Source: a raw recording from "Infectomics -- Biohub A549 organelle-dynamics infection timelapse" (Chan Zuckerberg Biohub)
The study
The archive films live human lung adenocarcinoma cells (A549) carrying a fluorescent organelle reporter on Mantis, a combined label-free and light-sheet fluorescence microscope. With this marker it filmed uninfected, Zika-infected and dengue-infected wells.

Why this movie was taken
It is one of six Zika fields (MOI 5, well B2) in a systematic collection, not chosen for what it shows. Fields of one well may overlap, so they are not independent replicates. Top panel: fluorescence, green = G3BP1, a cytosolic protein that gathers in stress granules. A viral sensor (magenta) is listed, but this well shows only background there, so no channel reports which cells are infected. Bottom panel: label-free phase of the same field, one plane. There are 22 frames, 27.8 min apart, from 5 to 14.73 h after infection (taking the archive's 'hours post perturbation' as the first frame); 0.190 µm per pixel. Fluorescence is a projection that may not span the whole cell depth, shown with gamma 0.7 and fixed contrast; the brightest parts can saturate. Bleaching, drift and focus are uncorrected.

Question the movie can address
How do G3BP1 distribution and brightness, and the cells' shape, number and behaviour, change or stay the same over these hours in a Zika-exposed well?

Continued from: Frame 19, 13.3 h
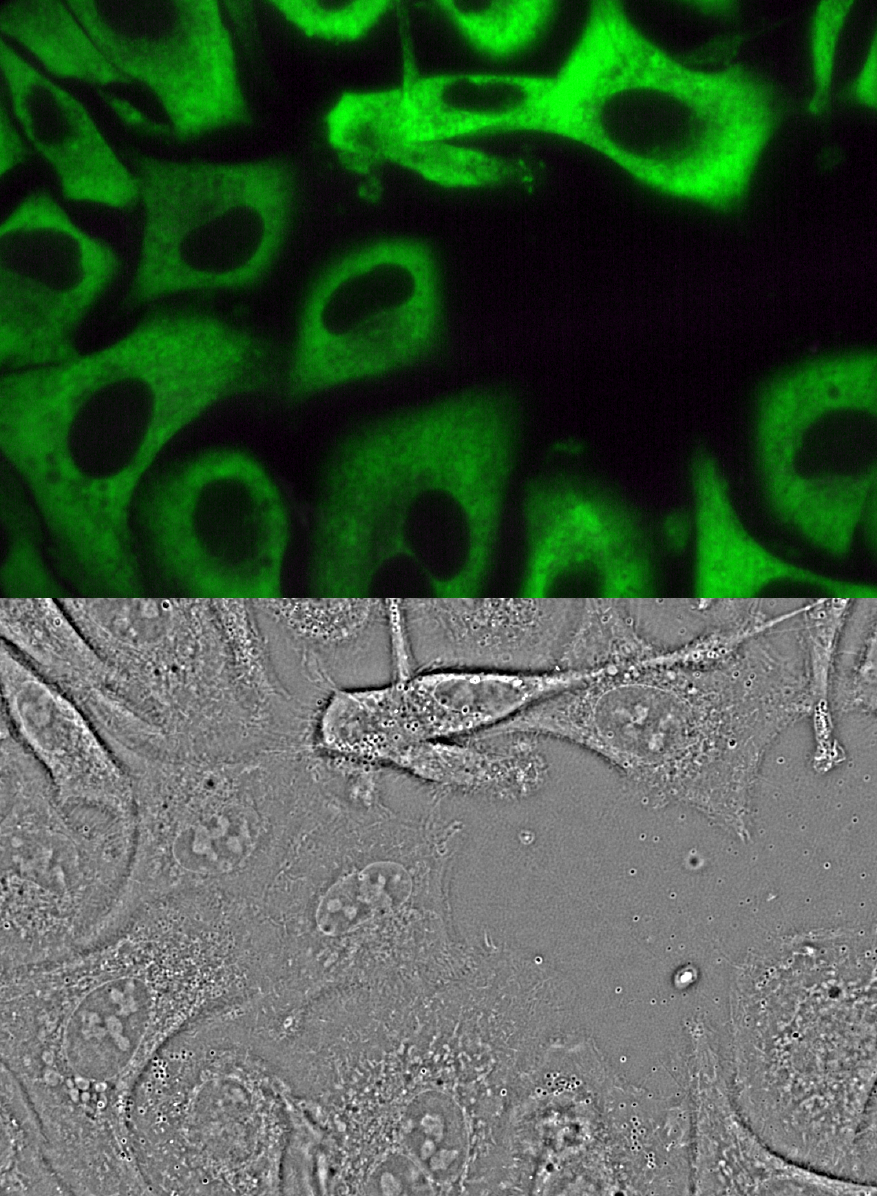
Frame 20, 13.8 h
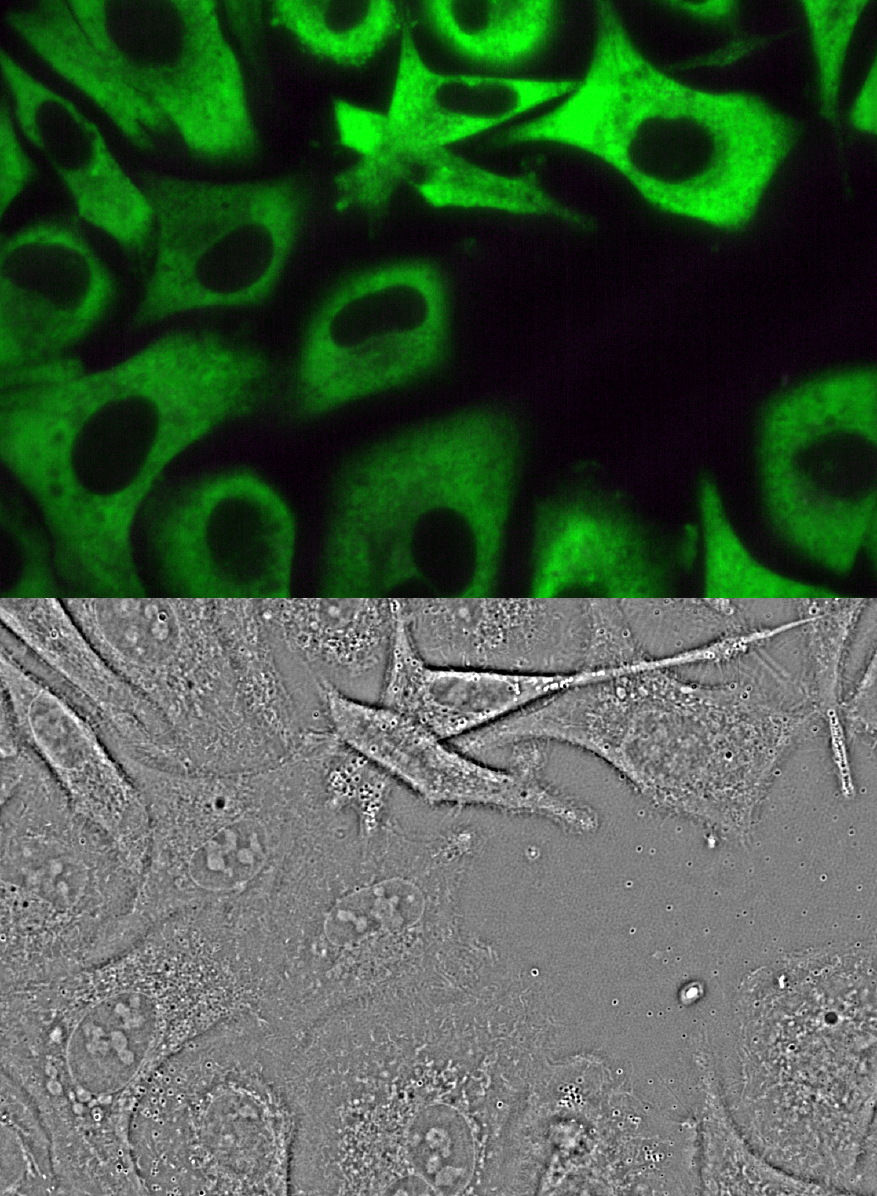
The two overlapping cells sort themselves into crossing bodies rather than parting. The inner upper-left daughter stretches into a straight, oblique body, and its process reaches about 15 µm further into the open area within the interval, ending in a narrower ruffled tip. The specks at that tip at 13.3 h are gone, which supports ruffles or vesicles over stress granules. The spindle-shaped cell keeps its long tail and broadens the base of its upward process, so the clear G3BP1-free nucleus in the pair is probably its own. A vesicle-rich, fingered lobe emerges on the other side of the daughter, probably the spindle cell's front passing under or over it. Such crossing further weakens contact inhibition as an explanation.

At the right edge, a cell's blunt, ruffled end has thinned to a straight process, suggesting its protrusion has stalled or is retracting. The lower right-edge cell's once scalloped nuclear outline is now a smooth oval, which supports a lobed nucleus that has rounded out.

G3BP1 otherwise stays diffuse, with no new division. One of the paired nuclei has largely left view, and no bright speck remains beside the other.

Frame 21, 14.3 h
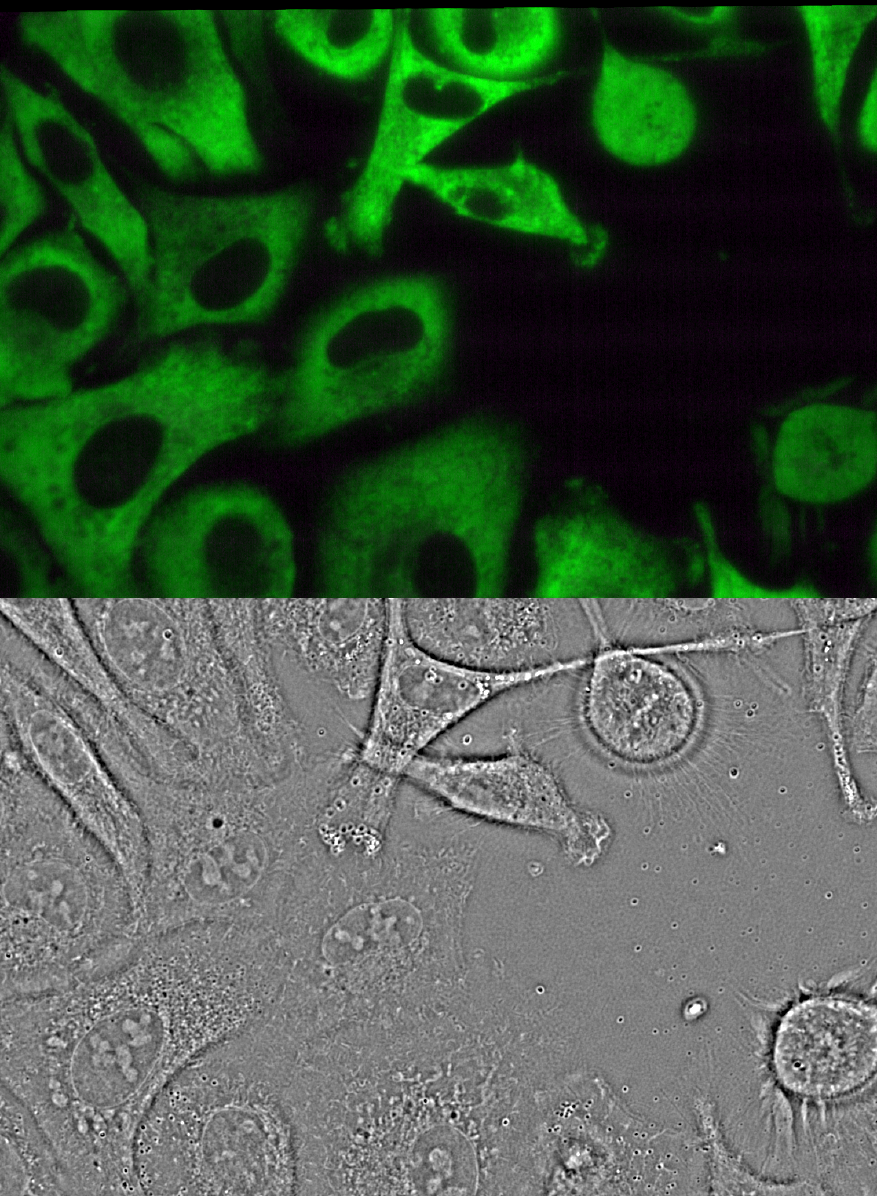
Two more cells round up within one interval, so mitotic entry probably continues at 14.3 h in this Zika-exposed well. The upper-right cell withdraws its broad lamella and the lower right-edge cell contracts, both leaving radiating retraction fibres that keep them anchored. G3BP1 now fills both interiors, as expected once the nuclear envelope breaks down. Their indistinct nucleoli at 13.8 h fit prophase. Smooth outlines without blebbing make death less likely, but division is not yet seen. Their lower G3BP1 brightness probably reflects mixing into the nuclear space and limited projection depth rather than protein loss.

The crossing pair disentangles. The inner daughter pulls its rear back to the crossing, reveals its own G3BP1-free nucleus and fans out its ruffled tip toward the open area. The spindle cell's front is now continuous with the vesicle-rich lobe, which confirms that the lobe and the other clear nucleus are its own.

G3BP1 elsewhere stays diffuse, without clear stress granules.

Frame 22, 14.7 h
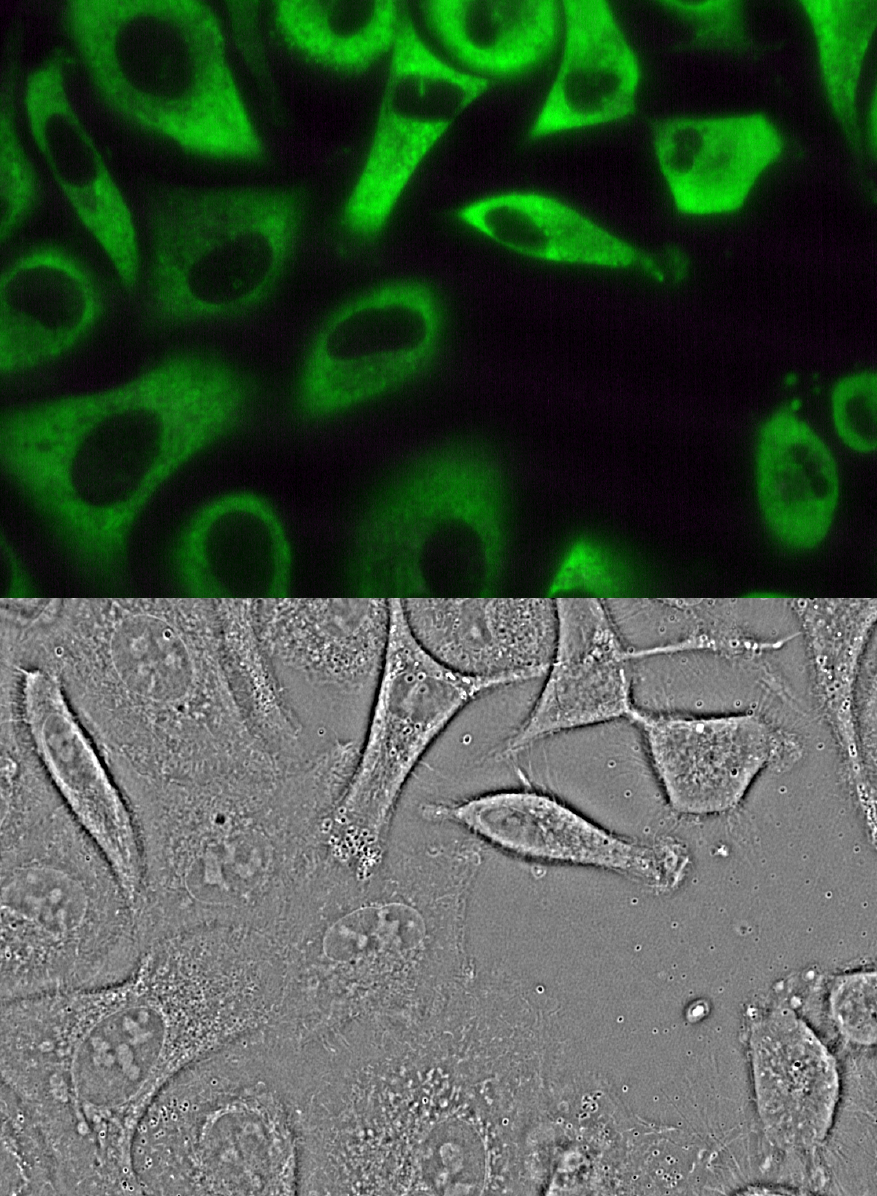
Both rounded cells have divided, confirming that they were in mitosis rather than dying. With the central and upper-left cells, and probably the left-edge one, that makes about five divisions by 14.7 h in this Zika-exposed well, though none of these cells is known to be infected. The upper-right daughters have flattened into angular cells, still joined by a narrow bridge, and the lower-right pair lies side by side. G3BP1 is being excluded from nuclei again, but two daughters, one per pair, show small, lobed dark regions, probably nuclei still re-forming around decondensing chromosomes. Round G3BP1-containing bodies beside the lower-right pair lie outside the main cell bodies, so they are more likely blebs or membrane remnants than stress granules.

The inner daughter breaks free of the spindle cell, drawing its rear into a short tail while its ruffled tip advances. The spindle cell's nucleus, notched since 13.8 h, is now crossed by a G3BP1 streak. A deepening fold is likely; prophase is possible, since the central cell showed a similar streak before it divided, but this nucleus still has a visible nucleolus.

Thin margins dim in fluorescence but persist in phase, suggesting a focal shift. G3BP1 otherwise ends as it began, diffuse and without clear stress granules.

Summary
These A549 cells keep G3BP1 dispersed in the cytosol and outside the interphase nucleus while they migrate and divide. In stressed cells generally, stalled translation lets G3BP1 condense with mRNA into granules, but no clear or spreading granule response appears from 5 to 14.7 h; the few specks beside the paired nuclei fade by 11.0 h.

The central cell divides by 6.9 h, the upper-left cell by 7.8 h, and a left-edge cell probably at 10.1-10.6 h. Upper-right and lower-right cells round up at 14.3 h and divide by 14.7 h. During rounding G3BP1 enters the former nuclear space, then is excluded again as daughters re-form nuclei.

Between divisions, cells remodel their margins around the open area. The spindle-shaped cell switches fronts at 9.2-10.1 h. It meets the inner upper-left daughter by 11.0 h, briefly draws apart, crosses it at 13.3-13.8 h and separates by 14.7 h. Probably shifting actin protrusion and rear contraction drive this. The inner daughter's contraction near 11.5 h is reversible. No cell clearly dies in view.

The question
The movie answers this partly. G3BP1 stays diffuse in interphase throughout (5.0, 8.7, 11.0 and 13.8 h). Uninfected fields from the same experiment look alike: diffuse G3BP1, sparse specks at similar or higher density, notched nuclei and dividing cells. Nothing here therefore separates the Zika well from uninfected cells. Shape and behaviour change strongly, through division, polarity switches and crossing. More cells occupy the view by the end, but divisions and movement across its borders both contribute.

Brightness shows no clear infection trend. The level in the dimmer, flatter parts of cells is nearly constant, while the brightest part of the range rises as compact cells enter and thicken. Flat cells dip at 11.5-12.4 h, but so do cells in uninfected fields, so the dip is probably optical; focus and bleaching remain uncorrected.

Without an infection readout, the cells may be uninfected, infected but unstressed, or blocked in granule assembly. The window may also be too early: in other A549 work Zika-induced eIF2α phosphorylation began after 12 h and peaked at 24 h (PMC10653888), and Zika reduced arsenite-induced granules at 24 h in Huh7 cells (PMC6613768). Granules lasting under 28 min, or outside the projection, could be missed.

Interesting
1. The lower central daughter's nucleus dents slightly at 9.6 h and is bean-shaped by 11.0 h, then partly relaxes, with a later G3BP1 swirl near the notch. In other studies, mature Zika factories give nuclei a bean-like shape by 24 h (PMC8699624). Here the sister nucleus dents as well, the upper-left cell was notched at 5.0 h, and uninfected cells show notches, so a post-mitotic centrosome-Golgi region is likelier. Test: stain dsRNA, NS3, Golgi and centrosome, against mock.

2. The lower right-edge cell has a scalloped, G3BP1-free zone at 5.0 h whose lobes are as empty as the nucleus; it smooths to an oval by 13.8 h, and the cell divides by 14.7 h. A lobed nucleus that rounds out before mitosis is likely, vesicles less so. Confidence in the division is high, in the zone's identity moderate. Test: image DNA and lamin with ER and lipid-droplet markers, then follow the daughters.

3. The upper-left daughters tend to be narrow: the inner one is long and motile apart from its compact phase at 11.5-12.4 h, and the outer one, among neighbours, becomes a slender spindle by 14.7 h. The central daughters spread flat. Free space alone does not explain the outer sister, so an inherited motility state is possible, but the sample is tiny. Test: track many sister pairs on micropatterns with an actin or Rac reporter, in mock and Zika wells.

